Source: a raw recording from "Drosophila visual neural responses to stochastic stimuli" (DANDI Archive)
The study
The authors alter ion channel expression in single cell types of the fly's motion-detection circuit and ask how the timing of excitatory and inhibitory inputs relates to the speed tuning of the direction-selective T4 (light-edge) and T5 (dark-edge) cells. T4 receives excitation from Mi1 and Tm3, and inhibition from Mi4 and CT1.

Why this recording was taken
It is one of many flies, of manipulated and control genotypes, imaged during visual stimulation; it was not chosen for what it shows. This living female fly overexpresses the potassium channel slowpoke in Mi1. T4 and T5 express GCaMP6f (brighter when calcium rises), imaged by two-photon in the optic lobe. Left: fluorescence, fixed contrast. Right: dF/F against each pixel's 25th percentile in the clip, -100% (black) to +420% (white). Clip 0-59.69 s, 195 frames, each averaging 4 raw frames (about 0.31 s, assuming 13 Hz; a header says 3 Hz). The session included random gratings, but stimulus content and times for this clip are not stored. No scale; orientation may be rotated or mirrored. Frames appear already motion-corrected: black margins and jumps are possible (57 raw frames moved back). Horizontal stripes or uniform flicker are probably stray stimulus light. Bleaching is uncorrected.

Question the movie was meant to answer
Does T4/T5 calcium fluorescence change during the session in this genotype, and if so where and when?

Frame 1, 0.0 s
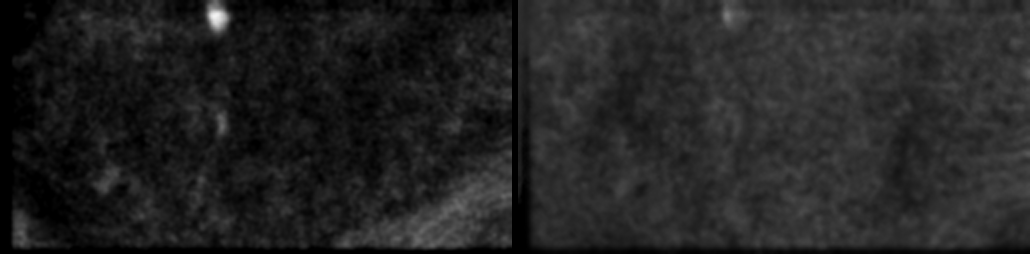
T4 and T5 are the first strongly direction-selective cells in the fly's motion pathway. T4 dendrites in the medulla read light edges, T5 dendrites in the lobula read dark edges, and the axons of both end in the four lobula plate layers, one per preferred direction. In T4, excitation from Mi1 and Tm3 meets inhibition from Mi4 and CT1, and the relative timing of these inputs helps decide which direction and speed drive the cell. Slowpoke is a calcium- and voltage-gated potassium channel, so extra slowpoke in Mi1 probably speeds its repolarization and makes the excitation it passes to T4 briefer. T5 does not receive Mi1 input directly. GCaMP6f reports the result as calcium in T4/T5, at a time resolution too coarse to show the input timing itself.

At the start, the T4/T5 population is mostly quiet: GCaMP6f is dim across the neuropil and dF/F lies near baseline. One compact spot at the tissue's edge is bright and above its own baseline, so it may be an active terminal or neurite, though tissue shift could do the same. A striated band in one corner is brighter but near baseline, suggesting denser label or autofluorescence rather than activity. The layers cannot be identified yet.

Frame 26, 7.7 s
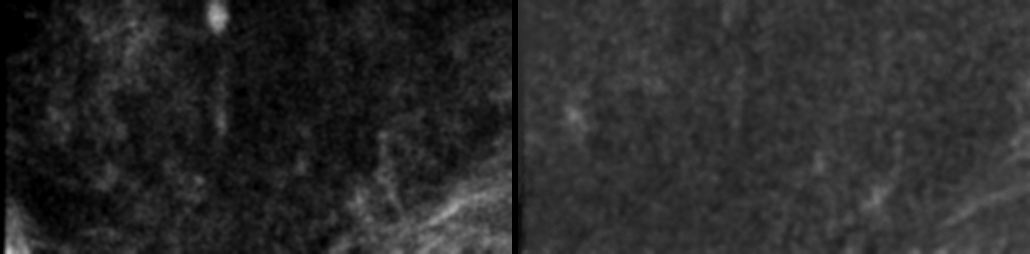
Most of the T4/T5 neuropil stays near baseline, with no rise shared across the population that would mark a strong common motion response. Labelled processes along the margin of the striated band brighten by 1.2 s, are strongest at about 3.1 to 3.4 s, roughly double their baseline, and then weaken to about half of that rise by 7.7 s. Calcium entering a bundle of T4/T5 neurites could do this, but a side branch comes into view at 2.5 s and the strands change their pattern, so the tissue probably also moved in depth. The band is therefore not simply static label, as I first suggested.

A better candidate for local calcium is a small patch on the opposite side of the neuropil, raised at 5.8 to 6.5 s, weak at 7.1 s and clear again at 7.7 s while its surroundings stay flat. It may be a few terminals or dendrites driven by their own part of the visual field. The compact edge spot stays bright but falls back toward baseline within about a second, so steady label explains it better than activity; its apparent surge at 4.6 to 5.2 s comes with a sideways shift of the whole tissue.

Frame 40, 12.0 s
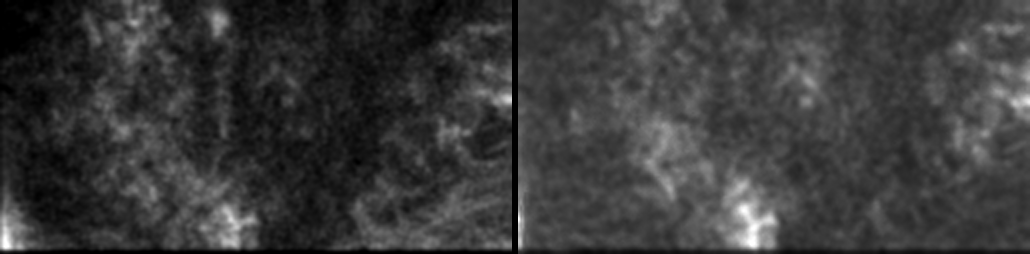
Groups of T4/T5 neurites now take up calcium, the first strong activity of the clip, and on the side opposite the striated band it advances in order. The neuropil stays near baseline through 9.2 s, then processes above the striated band brighten at 9.8 s. A broad patch on the opposite side follows weakly at 10.5 s. Its far end is strongest at 11.1 s, neurites closer to the centre brighten sharply at 11.7 s, and by 12.0 s the first part of the patch has faded while a cluster at the tissue's edge leads at more than 300% above baseline. A separate small group beyond it has also brightened.

T4 and T5 terminals are arranged retinotopically (PMC8769539), so a moving edge or grating bar driving neighbouring columns in turn would probably produce this advance. The stimulus is unknown, and T4 cannot be told from T5 here. The compact edge spot stays in place without brightening, arguing against a sideways shift or uniform stray light, but the striated band changes its pattern, so some depth movement may contribute. The small patch seen at 7.7 s had faded by 8.3 s, but the same site is far brighter at 11.1 s, so it is probably a repeatedly driven group of terminals or dendrites.

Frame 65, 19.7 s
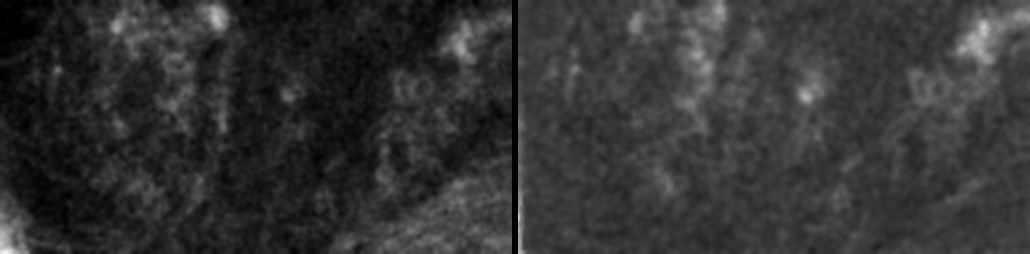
The front of calcium activity crosses the dark gap and reaches the T4/T5 neurites above the striated band, completing a sweep of about 2.4 s that began at the far end of the opposite side at 11.1 s. From the cluster at the tissue edge it passes through the lower part of the gap at 12.3 and 12.6 s, forms a chain beside the striated band at 12.9 to 13.2 s and arrives among the outer neurites at 13.5 s. Each site is active only briefly: the edge cluster falls from about 330% to 60% above baseline in 0.6 s, as expected once its drive has passed. One edge or bar crossing successive retinotopic columns probably explains this; a depth shift alone would hardly carry a bright patch along a curved path.

Behind the front the tissue does not return to rest. The outermost neurites surge repeatedly, peaking near 15.7 s, falling to about half by 17.2 s and peaking again near 19.4 s, without a further outward order. A strand of neurites in the opposite neuropil stays raised throughout. A small central spot, probably a few terminals or dendrites, weakens at 14.5 to 15.1 and 17.5 s but is bright at 15.4 to 16.0 s and again at 19.7 s. This suggests continued, changing local drive. The striated band stays near baseline, so it is mostly steady signal here.

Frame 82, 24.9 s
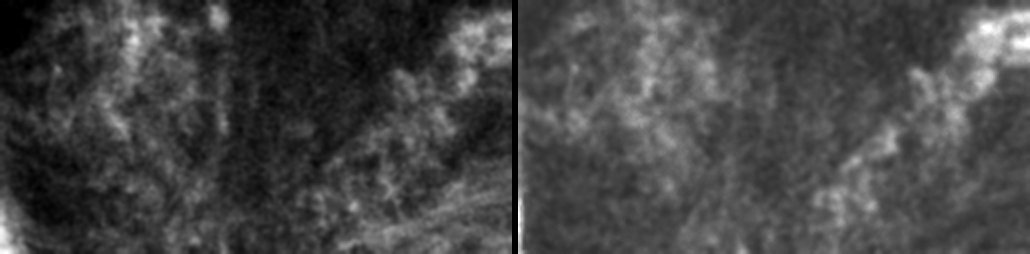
A second sweep of calcium crosses the T4/T5 population, in the same direction as the one at 11.1 to 13.5 s, on top of the broadest activity so far. Above the striated band, the outermost group falls by about half at 20.6 s, recovers and then strengthens, and a loop farther in joins by 22.5 s and is stronger from 23.4 s. The sweep itself begins in the opposite neuropil, weakly at 23.4 to 23.7 s. A cluster at the tissue edge leads at 24.0 s, the lower part of the dark gap follows at 24.3 s and is strongest at 24.6 s, and by 24.9 s the active chain runs along the striated band toward the outer neurites. Behind the front, a broad patch in the opposite neuropil also brightens.

The repeated path suggests motion again reaching the same retinotopic columns in the same order, though the stimulus is unknown. The compact edge spot brightens little and activity in the gap is confined to the front, arguing against stray light. Curved fibres come into view near the band, so depth movement may contribute, but it would not move the active patch in this order. The central spot flickers and is weak by 24.0 s, perhaps because its local drive has ended.

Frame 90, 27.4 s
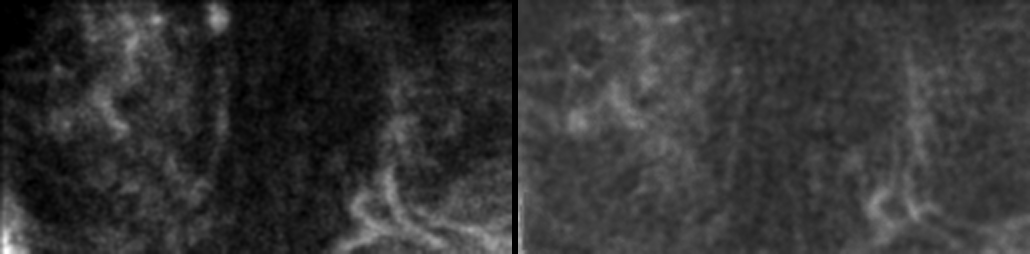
The sweep reaches the outer T4/T5 neurites and the broad activity then ends, but a change of imaging depth makes part of its decline hard to read. The brightest point above the striated band moves outward until 25.5 s, and the outermost neurites fall sharply by 25.8 s, are still modestly raised at 26.2 s and lie near baseline by about 27.7 s. Over the same period a branching trunk, partly in view in the early quiet seconds, becomes clear with side arms joining the band, and the fibre pattern of the band changes with it. Its raised dF/F therefore probably comes from labelled fibres entering the plane, not calcium. The band looks like a fibre tract, perhaps T4/T5 neurites, and some of the active chain may have left focus.

The opposite side gives better evidence of calcium clearance: the broad patch there is strong at 25.2 s and fades gradually, while its main strand keeps its shape and the compact edge spot stays in place. A strand and a small outer group remain raised at 27.4 s, so the drive probably weakened without stopping everywhere.

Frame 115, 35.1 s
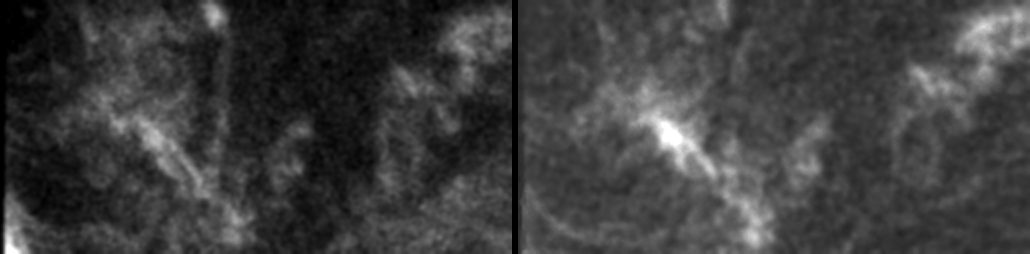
The T4/T5 population goes quiet and is then crossed by a sweep running opposite to the two before it. Leftover calcium signal fades by about 29.5 s, and until 32.6 s nearly all neurites lie near baseline, so the labelled cells have little ongoing activity without effective drive. The branching trunk fades gradually over the same period, probably as it leaves the imaging plane.

Outer neurites above the striated band lead at 33.2 s and those nearer the gap follow at 33.5 s. A pair of clusters takes over at 33.8 s, and processes within the dark gap follow at 34.2 to 34.5 s, reaching nearly 400% above baseline, so labelled neurites clearly fill its lower part. The gap's far border is active at 34.8 s and a long oblique strand in the opposite neuropil peaks at 35.1 s. Sites behind the front dim quickly, the gap cluster to about a sixth in 0.6 s. Separately, the outermost group above the band rises again from 34.5 s and is bright at 35.1 s.

An edge or bar moving across retinotopic columns the other way would probably produce this reversal. The compact edge spot barely changes, arguing against stray light, and although the band's texture alters, depth movement would not produce this order.

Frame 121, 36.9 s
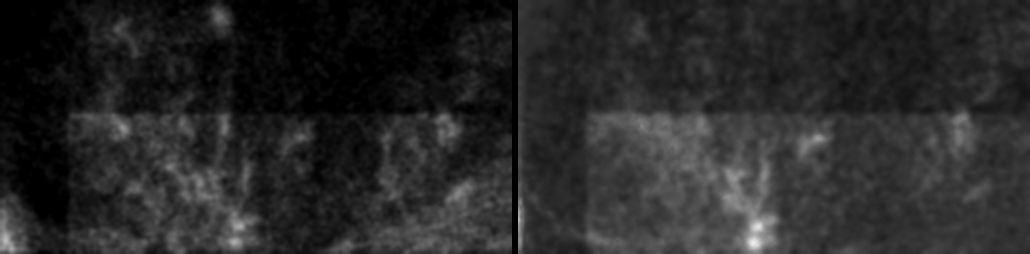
The sweep finishes in the far opposite neuropil and T4/T5 calcium then falls at different rates. The oblique strand drops to about half of its 35.1 s peak by 36.0 s and to about a third by 36.6 s, slower than the gap cluster before it, so some drive to the strand probably continues. Fine branches beyond its far end brighten at 35.4 s as the strand begins to dim, the next step in the same order, and a small spot near the compact edge spot is bright by 35.7 s. Above the striated band, the outermost group falls by nearly half at 35.4 s while looped processes farther in stay raised until about 36.0 s. The fibre pattern changes a little at 35.4 s, so a small depth shift may contribute.

A cluster at the strand's near end stays bright through 36.9 s and the patch in the dark gap persists, suggesting continued local drive or slower clearance there. The sharp-edged darkening at 36.9 s is a motion-correction margin, not inhibition.

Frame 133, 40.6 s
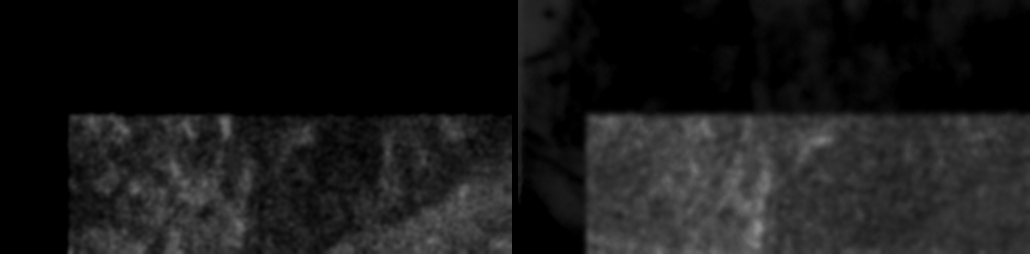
The T4/T5 population settles only partway, with no new strong calcium rise in the tissue that stays in view. The most active group, the neurite cluster at the near end of the former oblique strand, falls by about a third between 36.9 and 38.2 s, then fluctuates up to 39.7 s and is still more than 100% above baseline at 40.6 s. This tail outlasts by seconds the rapid clearance at other sites of the sweep, so weak continued drive to those neurites is more likely than slow GCaMP6f decay alone, though a small focus change could contribute. The patch in the dark gap also stays raised, without a clear trend, and the small spot near the compact edge spot is still bright at 38.2 and 39.4 s, when it is uncovered.

Above the striated band, a neurite group is moderately raised at 38.2 s and weaker at 39.4 s, so some local input probably continued. That region and the outer part of the opposite side lie outside the corrected frame at 37.5, 38.8, 40.0 and 40.6 s, so activity there cannot be followed continuously, and its blackness is missing data, not silence.

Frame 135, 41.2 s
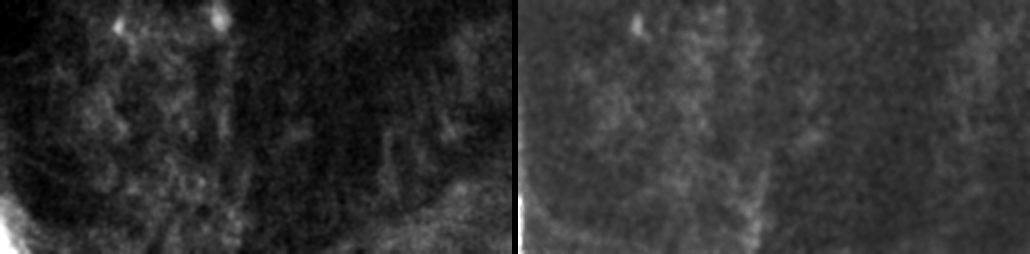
T4/T5 activity is far below the level of the last sweep but has not returned to rest. As the whole tissue comes back into view at 41.2 s, no strong response was under way in the hidden regions, yet the field still averages about 25% above baseline, compared with about zero in the quiet before 33 s, and much of the opposite neuropil is weakly raised. Above the striated band, the outer neurites are only slightly raised. The cluster at the near end of the former oblique strand stays about 110% above baseline, and the patch in the dark gap is weaker than at 40.6 s, as expected if its remaining drive is running down.

A small spot on the opposite side is also clearly above its baseline. It was bright at 35.7 s and again whenever uncovered at 38.2 and 39.4 s, so one or a few terminals or dendrites have probably been driven for over five seconds; a passing focus change is a weaker explanation. The steady compact edge spot near it stays close to baseline, arguing against a general brightness change. The very bright tissue at the corner on that side, bounded by a thin curved rim, has been in view since about 12 s and is more likely strong steady label than a response.

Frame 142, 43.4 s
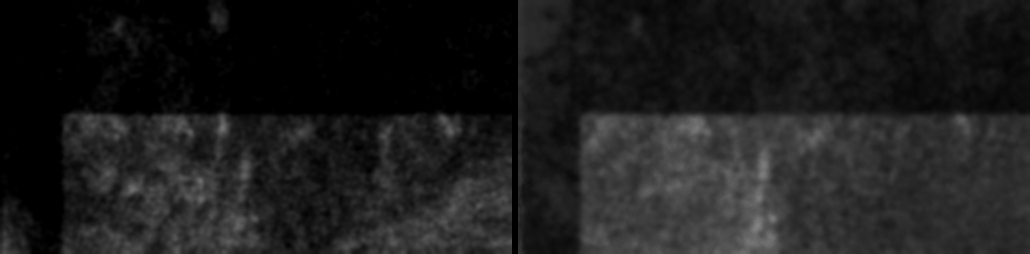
T4/T5 neurites on both sides of the dark gap are driven again, modestly and locally. The outermost group above the striated band takes up calcium first, at 41.5 s, and strengthens at 41.8 s. By 42.5 s activity includes a chain of loops and a short separate neurite farther in, toward the band. This inward spread resembles the first steps of the sweep at 33.2 s but is weaker and does not go on to cross the gap, so it may be a response to motion confined to a few columns, though the stimulus is unknown.

On the opposite side, the small spot that has stayed raised since 35.7 s brightens to about 215% above baseline by 42.5 s as neurites beside it also rise, while the nearby compact edge spot stays near baseline. The patch in the dark gap strengthens at 43.1 s.

The dimming of both active groups at 43.1 s cannot be read as calcium clearance, because missing data enter the average there; by 43.4 s most of that tissue is outside the corrected frame. The short neurite at its border remains only slightly raised.

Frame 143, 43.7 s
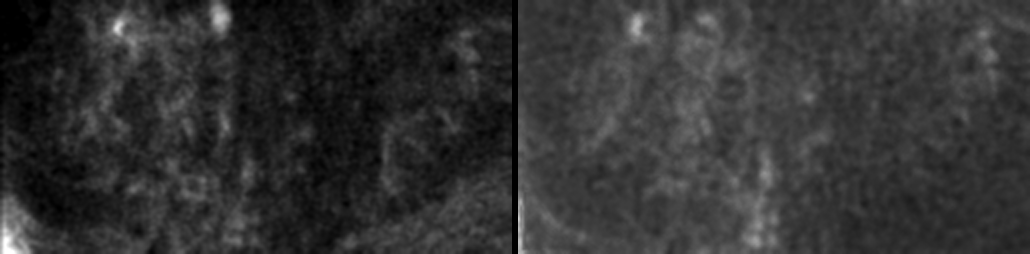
The T4/T5 response is shrinking to a few local sites rather than ending everywhere. With the hidden tissue back in view, the outermost neurites above the striated band are still modestly raised. The loops farther in, active at 42.5 s, are now near baseline, and the short neurite is only faintly raised. The loops remain visible in the GCaMP6f fluorescence, so loss of focus is a weaker explanation than calcium clearance after a brief drive, although the onset of their fall was partly hidden.

On the opposite side, the small spot is clearly above baseline, while the compact edge spot beside it is not. It has been raised in every clear view since 35.7 s, which suggests about eight seconds of drive to one or a few terminals or dendrites. Neurites around it are weakly raised. A beaded strand bordering the dark gap, at the near end of the former oblique strand, is a little brighter than at 43.4 s. It has stayed raised since the last sweep, probably from continued local input, though a small depth change could contribute.

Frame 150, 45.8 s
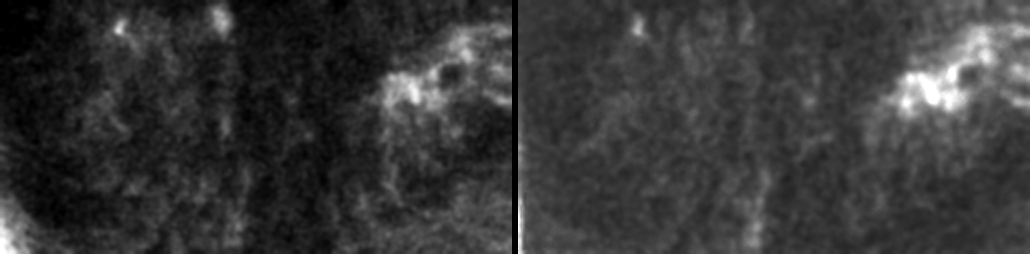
T4/T5 neurites above the striated band are strongly driven, after a weaker false start. Their loops take up a little calcium again at 44.0 to 44.6 s and fade by 44.9 s. The outer group begins to rise at 45.2 s and surges with a separate hooked neurite farther in at 45.5 s, and by 45.8 s the strongest calcium signal, more than 300% above baseline, lies in the inner cluster. This repeats the order in which the sweep of 33.2 to 33.8 s began, so motion again recruiting neighbouring columns is a reasonable guess.

The opposite side has not joined by 45.8 s. A strand below its small spot rises briefly at 44.0 to 44.3 s, then fades, and the spot itself weakens but persists. The beaded strand by the dark gap stays raised with little change. A rise confined to one side fits retinotopic local drive and argues against stray light. The striated band changes texture at 45.5 s, so a depth shift may have brought some active neurites into focus, but the further brightening by 45.8 s favours calcium entry.

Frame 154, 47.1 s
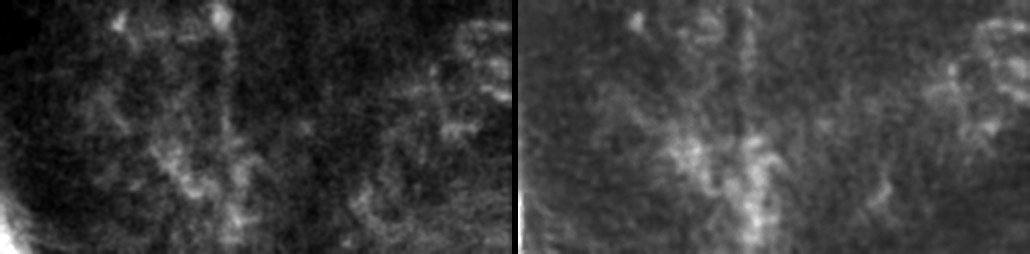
An ordered wave of calcium now crosses the T4/T5 population in about 1.3 s, along the same route and in the same direction as the sweep of 33.2 to 35.1 s. At 45.8 s the inner cluster above the striated band leads. Neurites closer to the dark gap take over at 46.2 s, along with fibres reaching toward the band, followed by loops within the gap at 46.5 s and the beaded strand on its far border at 46.8 s. By 47.1 s neurites in the opposite neuropil are active too. The cluster left behind dims stepwise to about a fifth of its peak by 47.1 s, as expected for calcium clearance after a brief drive.

A single edge or grating bar driving neighbouring retinotopic columns in turn probably explains this, though the stimulus is unknown. The repeat of an earlier order makes a chance patchwork of local responses unlikely. The compact edge spot keeps its place and changes little, arguing against lateral shift or stray light; changing fibre texture still allows some depth movement.

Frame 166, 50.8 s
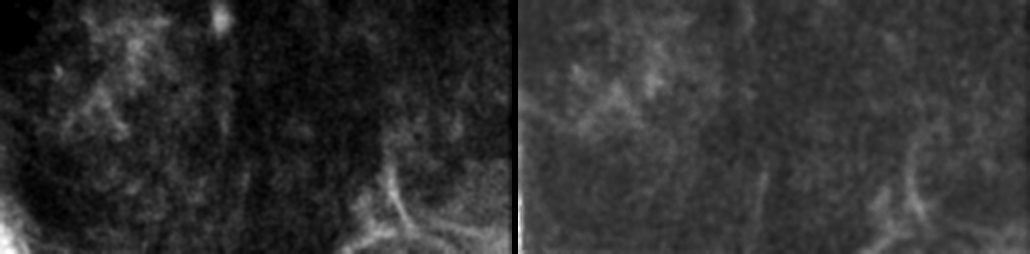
The calcium wave takes one more step into the opposite neuropil and then dies out. A broad strip of T4/T5 neurites farther from the dark gap is strongest at 47.4 s, and by 47.7 s the front has reached its far end while the beaded strand at the gap is fading, extending the sweep from above the striated band to about 2 s. The strip falls to half by 48.3 s and to less than a third by 48.9 s. This rapid decline fits calcium clearance once the edge or bar has probably left those columns, though focus may contribute. The outer loops above the band stay raised until about 49.5 s and fade by 50.5 s, so their drive does not follow the wave exactly.

The branching trunk returns, partly visible at 48.9 s and clear from 49.5 s, as it did after 25 s, and the band's fibre pattern changes with it. Its fibres, and a thin one at the gap, probably entered the plane through depth movement, so their raised dF/F is not good evidence of activity. This also makes the loops' late fade uncertain. Weakly raised branches in the opposite neuropil at 50.8 s could be residual drive or the same shift.

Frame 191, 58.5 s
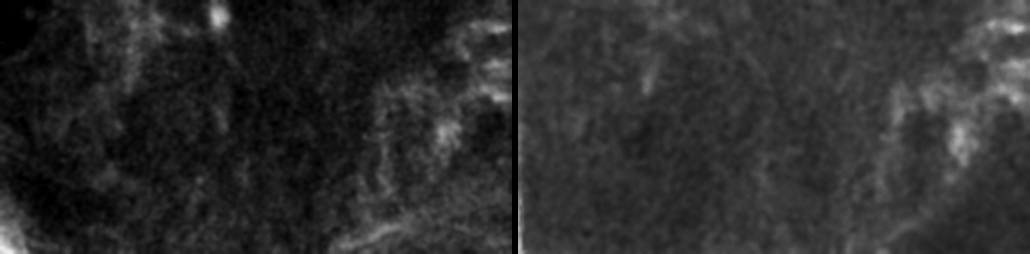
The T4/T5 population sinks back to rest and is then strongly driven again. Branches in the opposite neuropil stay raised through 53.2 s, fade by about 55 s and are almost flat by 57.2 s. Their persistence suggests weak residual drive, but the branching trunk also fades over these seconds, probably as it leaves the plane, so a shared depth drift could explain part of the loss.

From 57.5 s, the outer neurites above the striated band, loops and a compact cluster farther in take up calcium almost together and peak at about 58.2 s. By 58.5 s the outermost neurites are already weakening, and only a short neurite and faint branches rise in the opposite neuropil. Unlike the sweeps at 33.2 and 45.5 s, this start does not move across the gap within a second or two, so it is probably drive to a limited set of retinotopic columns. The compact edge spot barely changes, arguing against stray light, but altered band texture allows some refocusing. A strong response this late shows that the quiet phase was not lasting loss of responsiveness or severe bleaching.

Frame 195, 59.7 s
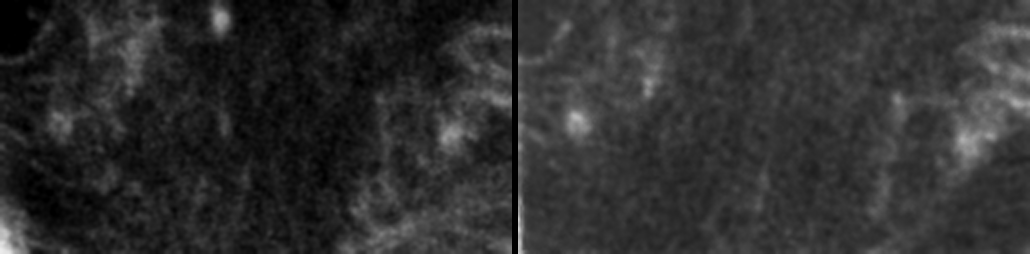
The T4/T5 response spreads to a new site in the opposite neuropil while the group that started it weakens. Outer neurites above the striated band lose much of their signal by 59.1 s but stay raised, while the compact cluster farther in remains active, so its drive probably continues. Across the gap, a small cluster that was little raised at 58.5 s brightens at 58.8 and 59.1 s and is bright from 59.4 s. It lies where a small patch was active at 7.7 s and strongly at 11.1 s, so the same few terminals or dendrites have probably been driven again. A curved fibre at the tissue's edge appears alongside it, so depth movement may contribute; the steady compact edge spot argues against stray light.

The clip ends mid-response. T4/T5 calcium clearly rises and falls in recurring bouts here, some of them ordered sweeps across the population, but without stimulus times nothing in their timing in this one fly can be attributed to slowpoke in Mi1.

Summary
T4 and T5 compute local motion direction from differently timed inputs. In T4, excitation includes Mi1, where extra slowpoke probably shortens the signal. GCaMP6f shows the cells' calcium output, not the input timing.

The population was mostly quiet until about 9 s. Four ordered sweeps of calcium then crossed it, each in about 2 s. At 11.1-13.5 and 23.7-25.5 s activity ran from the opposite neuropil, through the lower part of the dark gap, to the neurites above the striated band. At 33.2-35.4 and 45.5-47.7 s it ran the other way along much the same route. Most sites were active for under a second as the front passed. Between the two sweeps of each pair, scattered neurites stayed raised or flickered (about 14-23 and 36-45 s), while the tissue was near rest at 29.8-32.6 and 56-57.2 s. A further bout above the band began at 57.5 s without crossing the gap. T4/T5 are retinotopic (PMC8769539), so edges or bars moving in opposite directions would probably produce such sweeps.

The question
Yes: T4/T5 calcium fluorescence clearly changes, in brief recurring events rather than a lasting trend. The largest changes are the four sweeps, in which neurites above the striated band, in the lower gap and in the opposite neuropil reach 200-400% above baseline in turn. The compact edge spot stays comparatively steady, arguging against stray light, and depth movement would not carry a patch in order along a curved path. Depth changes do blur other declines, notably at 25.8 and 49.5 s, and frames such as 40.6 s lack tissue. Another fly without the slowpoke manipulation, labelled as a genetic control, shows sweeps at nearly the same times and in the same order across the image, at 23.7-25.2 and 45.8-47.4 s, with the first and third partly hidden by missing frames. Two further slowpoke flies show matching events. The sweeps therefore probably follow a shared stimulus schedule and are not specific to slowpoke in Mi1. T4 cannot be separated from T5, and neither speed tuning nor a slowpoke effect can be judged.

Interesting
1. Sweep direction reverses. Two sweeps run one way and two the other, about 12 s apart within each pair. The order is nearly certain; opposite motion directions are the likely cause, and the two members of a pair could be light and dark edges, which is a guess. Record stimulus times and present light and dark edges separately in known directions.

2. Activity persists between paired sweeps. After the third sweep, one cluster by the gap and a small spot near the edge stayed raised until the fourth, some ten seconds, while the gap cluster cleared within 0.6 s. Four other flies also averaged brighter between paired sweeps than in the rest before the third. Continued drive from whatever stays on the screen is possible, but imaging depth differed between these periods, so confidence is moderate. Image a volume with a static red marker during timed stimuli, comparing genotypes.

3. The branching trunk becomes clear just after the second and fourth sweeps, at 25.2-25.8 and 48.9-49.5 s, together with a changed fibre pattern in the band, then fades over several seconds. It was also partly visible from 2.5 to 11 s without a preceding sweep, so a depth shift, perhaps from fly movement, is more likely than calcium in the trunk. Two events may be coincidence, so confidence in a link to the stimulus is low. Film behaviour alongside imaging with a red marker.

